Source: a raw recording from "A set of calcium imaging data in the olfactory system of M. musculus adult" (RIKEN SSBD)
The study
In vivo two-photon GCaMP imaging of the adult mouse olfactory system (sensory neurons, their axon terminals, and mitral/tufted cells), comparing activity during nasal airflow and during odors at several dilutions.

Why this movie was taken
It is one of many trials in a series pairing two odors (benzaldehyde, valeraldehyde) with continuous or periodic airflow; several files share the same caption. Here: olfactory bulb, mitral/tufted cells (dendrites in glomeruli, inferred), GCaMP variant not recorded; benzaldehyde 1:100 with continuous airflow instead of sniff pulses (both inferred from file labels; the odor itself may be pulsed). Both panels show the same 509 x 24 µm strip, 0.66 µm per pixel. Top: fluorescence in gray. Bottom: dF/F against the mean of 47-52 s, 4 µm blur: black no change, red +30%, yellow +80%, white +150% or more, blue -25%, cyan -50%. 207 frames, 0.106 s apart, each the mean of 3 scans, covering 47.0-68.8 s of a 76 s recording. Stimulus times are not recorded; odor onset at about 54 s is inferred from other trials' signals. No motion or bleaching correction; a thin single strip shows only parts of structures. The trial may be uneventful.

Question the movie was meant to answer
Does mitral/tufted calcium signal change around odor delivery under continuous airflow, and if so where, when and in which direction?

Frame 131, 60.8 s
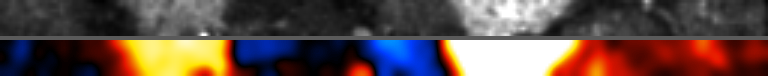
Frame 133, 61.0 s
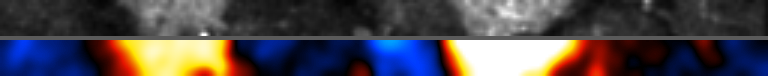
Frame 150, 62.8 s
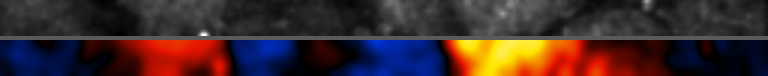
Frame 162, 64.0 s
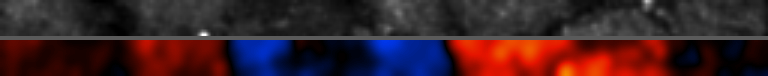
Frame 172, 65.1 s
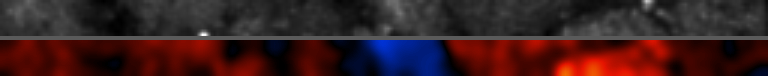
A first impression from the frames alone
One glomerular domain keeps pulsing, slightly faster, after the shared pulse train stops. Seen: the dome, the neuropil past its rim, the compact profile and the end domain miss the beat due near 60.85 s and go quiet or undershoot. The 70 µm domain falls to about +200% at 61.0 s, rebounds to about +285% at 61.2 s and +220% at 61.7 s, then shows smaller bumps near 62.2, 63.2, 64.0 and 64.5 s. The first after-bursts are about 0.5 s apart, against 0.6 s during the train. Established: external tufted cells can burst intrinsically, and sister cells are electrically and synaptically coupled. Inference: this glomerulus may free-run as a damped oscillator once its drive stops, a short trace of the stimulus rhythm. It also burst spontaneously before the odor, which fits an intrinsic burst generator. Residual odor pulses seen only by its most strongly driven receptors remain possible.

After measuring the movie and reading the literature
One glomerulus keeps pulsing after the odor stops
In two of two matching trials, one strongly driven patch of mouse olfactory bulb gave two clear and one weaker shrinking pulse about 0.5 s apart after a train of beats every 0.6 s had ended, while most neighbouring patches stopped; what makes this rhythm was not tested.

First, what could not be tested: these files have no sensory-terminal signal, valve or flow record, breathing trace or change of pulse rate. They show a rhythm but not its cause.

Each glomerulus collects one receptor type, and its mitral and tufted cells normally follow the nasal rhythm. Here benzaldehyde drives several domains at 0.6 s per beat. After the train ends, past-rim neuropil, end domain and compact profile show no after-peaks above noise in either continuous-airflow trial. The roughly 70 um domain goes on.

In this movie its after-bursts come 0.49, 0.51 and 0.48 s apart; in the matching trial 0.49, 0.49 and 0.51 s, although that train begins about 1.1 s later. Train intervals are 0.593-0.594 s with SD 0.005-0.011 s. The first two after-bursts exceed even the domain's spontaneous bursts; the third is weaker, and later bumps are irregular. Smooth decay with noise gave nothing similar in 5,000 surrogates per trial. Saturation, duplicate frames and motion do not explain it, nor should averaging three scans, though aliasing of a much faster rhythm cannot be wholly excluded.

Some results go against the original wording. Domain 140-220 gives one extra bump at +0.34 s in both trials, and the dome one in movie 33. The domain's spontaneous bursts are irregular, so they do not reveal a resting 2 Hz pacemaker. The full post-offset spectrum peaks at 1.8-1.9 Hz.

Continued 0.6 s odor pulses fit the after-period poorly in 2 of 2 trials. With periodic airflow, 2 of 2 trials pass through short cycles of 0.41-0.54 s before re-locking to airflow at a new phase; a simple sum of odor and airflow trains misplaces those peaks. With valeraldehyde, which hardly drives the domain, 0 of 2 trials show it.

The favoured inference, about even odds, is a still-active glomerular network free-running near 2 Hz from the last pulse. The main rival is a rhythm already present in sensory axons or air at offset. External tufted cells and gap junctions are not tested.

The source text was unavailable. The nearest paper opened, PMC5776129, describes slow rhythmic depolarisation of glomerular circuits in slices; PMC3432043 describes 2 Hz oscillations tied to breathing. What remains new is the in vivo after-rhythm of one glomerulus, faster than its former drive and timed from the last beat, in two of two trials of one field of view.

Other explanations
1) Sensory input already carries the after-rhythm (receptor neurons oscillating, residual odor interacting with flow, or valve/flow ringing at offset). Fits timing locked to offset and the +0.34 s bump of domain 140-220 in 2 of 2 trials; against, 3 of 5 other domains show no after-peaks above noise in either trial. Untested; 0.3. 2) Continued odor pulses at 0.6 s: rejected as pacing in 2 of 2 trials; 0.05. 3) Breathing or movement: phase agrees between two trials to about 20 ms; motion peaks recur near 2.7-2.8 Hz, with others at 1.2-1.5 and 3.3-4.4 Hz, and little near 2 Hz (0.001-0.041 px). Breathing not recorded; 0.08. 4) Overlap of two pulse trains: for 35/36 only; the simple version misplaces peaks, though variable latency was not modelled. It cannot explain 33/34. 5) Artefact of imaging, averaging or excerpting: 0.02. Remaining 0.05: other or mixed.

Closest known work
Nearest opened: PMC5776129 (passages read): slices, rhythmic long-lasting depolarisations in mitral cells and external tufted bursting, citing Schoppa & Westbrook 2001 for slow rhythmic oscillations of the glomerular network. Same: slow rhythm in glomerular circuits. Differs: in vitro, no odor train. Left as new: in vivo after-bursts of one glomerulus, about 0.5 s apart, timed from the last 0.6 s beat, in 2 of 2 trials.
PMC3432043 (passages read): rat mitral/tufted slow oscillations near 1.9-2.0 Hz, tied to breathing (r 0.96) with intrinsic components proposed; differs: no run after a train in the passages read; it keeps the breathing rival alive. PMC8059884 (passages read): some glomeruli have glutamate signals returning slowly after odor; differs: no after-rhythm in the passages read. PMC3610170 (passages read): offset responses from sniff bursts in awake mice. PMC4254087 (passages read): mitral rhythm near 1.5 Hz at breathing rate. Not readable: Patterson 2013, PMC3761593 and Carlson 2000, PMC6772924. Matsumoto 2009 (odor-induced persistent discharge) and Schoppa & Westbrook 2001 seen only as citations.

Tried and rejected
Saturation, duplicate frames, global brightness and motion as causes: not supported. Smooth indicator decay plus noise: 0 of 5,000 surrogates per trial; a crude deconvolution also gives separate rate peaks. Continued 0.6 s pulses: rejected. Spontaneous bursts as proof of a pacemaker: rejected, irregular. Cross-trial alignment by correlation: 0.78 at zero lag but 0.89 at -0.5 s, so it shows the period, not a unique alignment; alignment rests on the first three peaks. Fit of a drifting single train to 35/36 (R2 0.89, 0.92) used the observed peak times and is not independent evidence. Other regions have small post-offset spectral peaks in movie 33 (tuft 1.8 Hz, past-rim 2.1 Hz), about a tenth of D70's or less; neuropil spread is possible.
Averaging and excerpting: each frame averages 3 scans (0.106 s). Sub-frame peak times in the train scatter by 5-11 ms in interval, so a 0.1 s shortening is resolved. A rhythm above 4.7 Hz could alias, though averaging three scans would weaken it; raw 28 Hz scans were not available. The strip covers part of each glomerulus, and the file ends at 68.8 s of 76 s, after the effect.

